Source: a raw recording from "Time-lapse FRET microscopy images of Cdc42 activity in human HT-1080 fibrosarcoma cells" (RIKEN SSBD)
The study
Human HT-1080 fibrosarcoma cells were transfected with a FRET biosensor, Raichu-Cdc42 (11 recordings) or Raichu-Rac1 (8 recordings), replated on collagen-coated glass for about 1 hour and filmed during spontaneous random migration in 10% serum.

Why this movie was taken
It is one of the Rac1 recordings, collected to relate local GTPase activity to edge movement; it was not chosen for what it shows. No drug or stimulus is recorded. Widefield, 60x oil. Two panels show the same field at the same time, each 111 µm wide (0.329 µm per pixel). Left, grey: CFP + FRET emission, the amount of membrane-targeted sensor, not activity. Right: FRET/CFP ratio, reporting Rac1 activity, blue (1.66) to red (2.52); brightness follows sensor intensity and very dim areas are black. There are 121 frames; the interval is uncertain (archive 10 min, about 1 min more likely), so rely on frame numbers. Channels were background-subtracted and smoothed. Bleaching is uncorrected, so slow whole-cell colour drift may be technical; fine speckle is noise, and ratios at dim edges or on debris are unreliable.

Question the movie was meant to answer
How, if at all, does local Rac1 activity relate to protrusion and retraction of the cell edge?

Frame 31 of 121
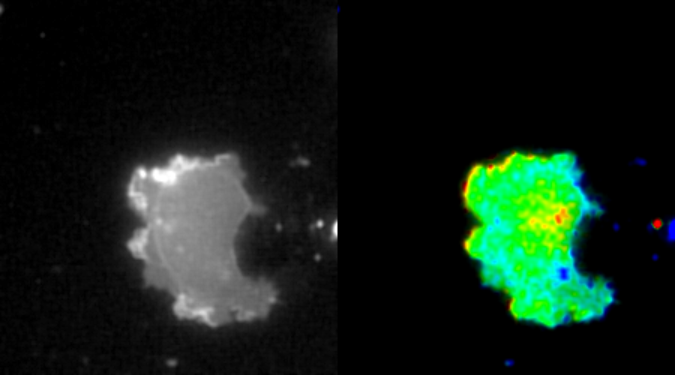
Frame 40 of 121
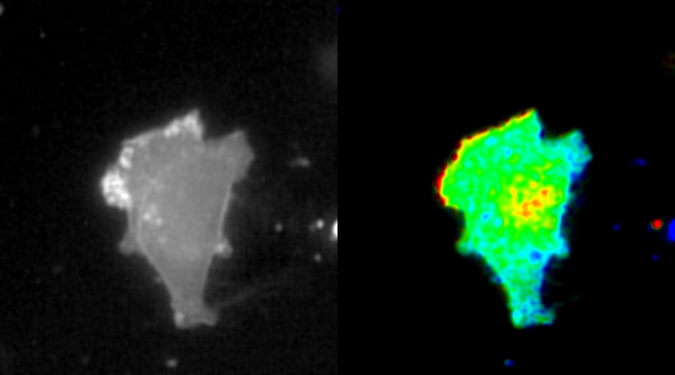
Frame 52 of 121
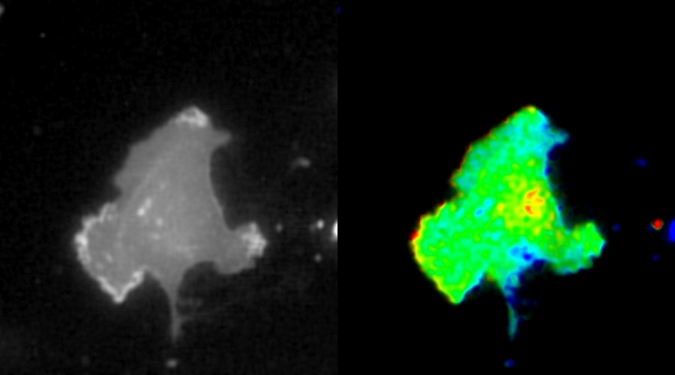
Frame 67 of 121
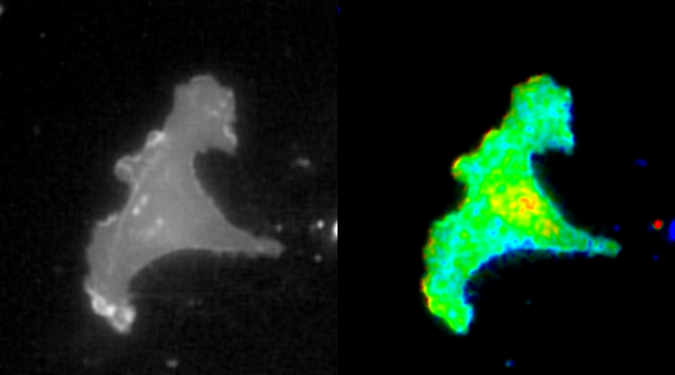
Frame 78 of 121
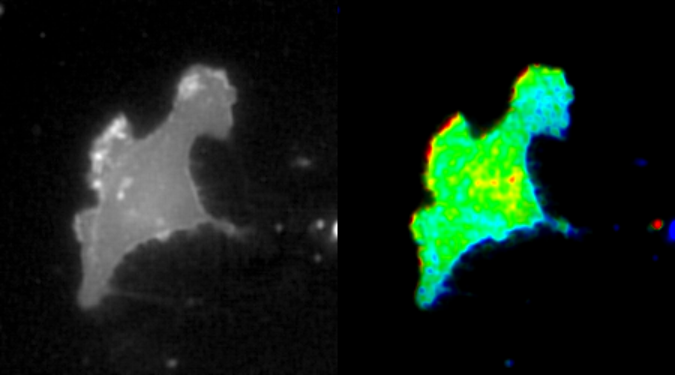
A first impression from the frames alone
Ruffling and raised Rac1 seem to travel sideways round the cell edge, mostly counterclockwise, instead of switching between random sites. Seen in frames: after running from the left margin over the top in frames 1-25, dense ruffles restart at the upper-left shoulder (28-35). They are strongest on its left flank at 40, on a left lobe at 42, on the mid-left lobe at 45-52, and at the lower end of that side at 66-69. The strongest Rac1 rim follows the same order over 38-49. The sequence seems to repeat in part: upper-left crest at 90 to lower-left corner at 97-103; lower margin at 86-90 to its opposite corner at 92-97, then low on that flank by 107; and left edge to underside of the lower-left lobe at 110-121. The notes describe these as separate competing lobes. Inference: a laterally propagating excitable Rac1/actin wave could produce neighbour-to-neighbour succession. Against a fixed handedness, frames 1-25 ran clockwise, and ruffles on the upper lobe moved from its tip to its opposite side at 62-67 and 79-90. Established knowledge: lateral protrusion waves occur in other spreading and migrating cells.

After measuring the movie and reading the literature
Ruffles sweep the edge without preferred direction
In one crawling cancer cell a patch of ruffling moved in steps round the left edge, but new ruffles there often restart in place, the cell shows no preferred direction of rotation, and part of the seemingly high Rac1 on its left edge probably comes from misaligned colour channels.

Two limits come first. The direction claim came out against the finding, and the test for spread to neighbours was biased toward it and could not be rerun within the call budget.

The cell does show the best stretch described. Between frames 37 and 48 dense ruffling leaves the upper-left edge, passes down the left flank and is succeeded by a mid-left lobe, whose lower side ruffles by 51-55. It is stepwise: at 42-43 the old ruffle withdraws inward while a lobe about 21 um away brightens. This is one clear sweep in one cell. Before it, at 26-36, the strongest ruffle has no steady order.

Do new ruffles favour neighbouring edge? In this cell births lie nearer to recent ruffles than permuted births at three of three settings; across the three other cells this was significant in four of nine cell-settings. But the permuted sites excluded recently bright edge and the real ones did not. Of 26 listed births, 12 restart in place and 14 are displaced, nine counterclockwise and five clockwise. So persistence and restarting are shown, and lateral recruitment beyond chance is not.

There is no net rotation. Bright segments average -0.05 um/frame with block t -0.06, and windowed asymmetry matches mirror-symmetric surrogates. Of three late 'repeats', one moved clockwise first, one reversed, and one drifted counterclockwise with reversals. A weak wave would escape these tests.

The Rac1 half needs caution. In this movie the rim ratio tilts constantly, high at upper left, along the same axis as an offset between channels measured inside the cell. Correcting that offset removes nearly half the tilt; about twice the shift removes all. Misregistration is inferred as a contributor. Two other cells have smaller interior offsets with little tilt, and this cell travels up-left, so real polarity may remain. After correction the ratio mostly follows the ruffle from frame 40, not before, with best correlation at zero lag. Rac1 accompanies ruffles; leading or causing them is untested.

Processing could contribute. Widefield images sum folded membrane into brightness, so density is not protrusion. Rim averaging and smoothing blur over about 2-3 um, which can join close births but cannot make a 21 um jump. Sampling every few frames, as the first reader saw it, makes separate lobes look like one sweep. The frame interval is uncertain, so no speed per minute is given.

PMC4669460, from this dataset, already reports laterally propagating protrusion, with a symmetric kernel. What remains is a null result on handedness and a registration warning for Rac1_cell08.

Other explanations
1) Separate competing lobes that flare and restart in a protrusive sector which slowly relocates. For: 12 of 26 in-place restarts; coexisting lobes at 43-62; old ruffle moves inward while another starts. Against: images at 37-41 show continuous shift along one margin; the displaced births lie at about 10 um against a null of 15.3, not tested for significance. About 0.35.
2) Persistent counterclockwise wave. For: 37-55, lower margin 84-98, drift in 107-121, and births 13/6 at one setting. Against: cw at 16-22, 77-89 and 88-98; zero mean motion. About 0.03. A faint wave could be missed.
3) Channel misregistration contributes much of the upper-left Rac1 rim. For: axis of rim bias (about 30 deg) equals that of the interior offset (about 31 deg), and it persists at 41-60 when leftward travel stopped. Against: the interior offset removes only about 45%; cells 02 and 07 also have interior offsets (0.21 and 0.15 px) with little rim bias; the cell travels up-left (-44, +39 um), so true front polarity may remain. As a major contributor about 0.75. It does not explain density ruffles.

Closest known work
Nearest: PMC4669460 (opened), same dataset and cell type. Same: lateral propagation of protrusion. Differs: edge displacement and a symmetric kernel, not sensor density; no handedness in the parts read. Left as new: only a null result on handedness in 4 cells and a registration warning for this file.
PMC2573959 (opened, passages): Rac1 FRET in HT1080, 1-min steps; shape change precedes Rac1/Cdc42 by 6-8 min; no lateral travel in passages read. My density-ratio correlation is best at zero lag but uses density, so it is not a test of theirs.
PMC3086868 (opened, passages): travelling protrusion waves in keratocytes at high adhesion.
PMC7380942 (opened, passages): Rac1/RhoA waves from front to rear, not round the rim.
PMC3914813 (abstract opening only): protrusions travelling along the perimeter have been observed.
PMC3305346 (abstract only): curvature waves in Dictyostelium.

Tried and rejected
Net-handedness p values from surrogates discarded: fixing the spectrum makes the null too narrow. They had conflicting signs in this movie anyway: density arc -0.041, density angle +0.026, corrected ratio +0.024, edge speed -0.067 and -0.077. Lobe labels at a fixed threshold merged frames 1-44 into one lobe, so slopes (3 ccw, 6 cw in this cell) were not used. First birth test used random dark sites and crashed partway. The permutation test excludes recently bright sites only from its null, so its p values are too small for the claim of neighbour spread; a corrected version was not run. Positive control: wave of 2 markers/frame at amplitude 0.3 moved net asymmetry from -0.05 to +0.20, at 0.15 only to +0.05; 1 marker/frame gave -0.05 and +0.03, so slow or weak waves are missed. About eight windows, settings and signals were compared per cell without multiple-test correction. Channels were rebuilt from 8-bit display colours, so offset size is approximate.

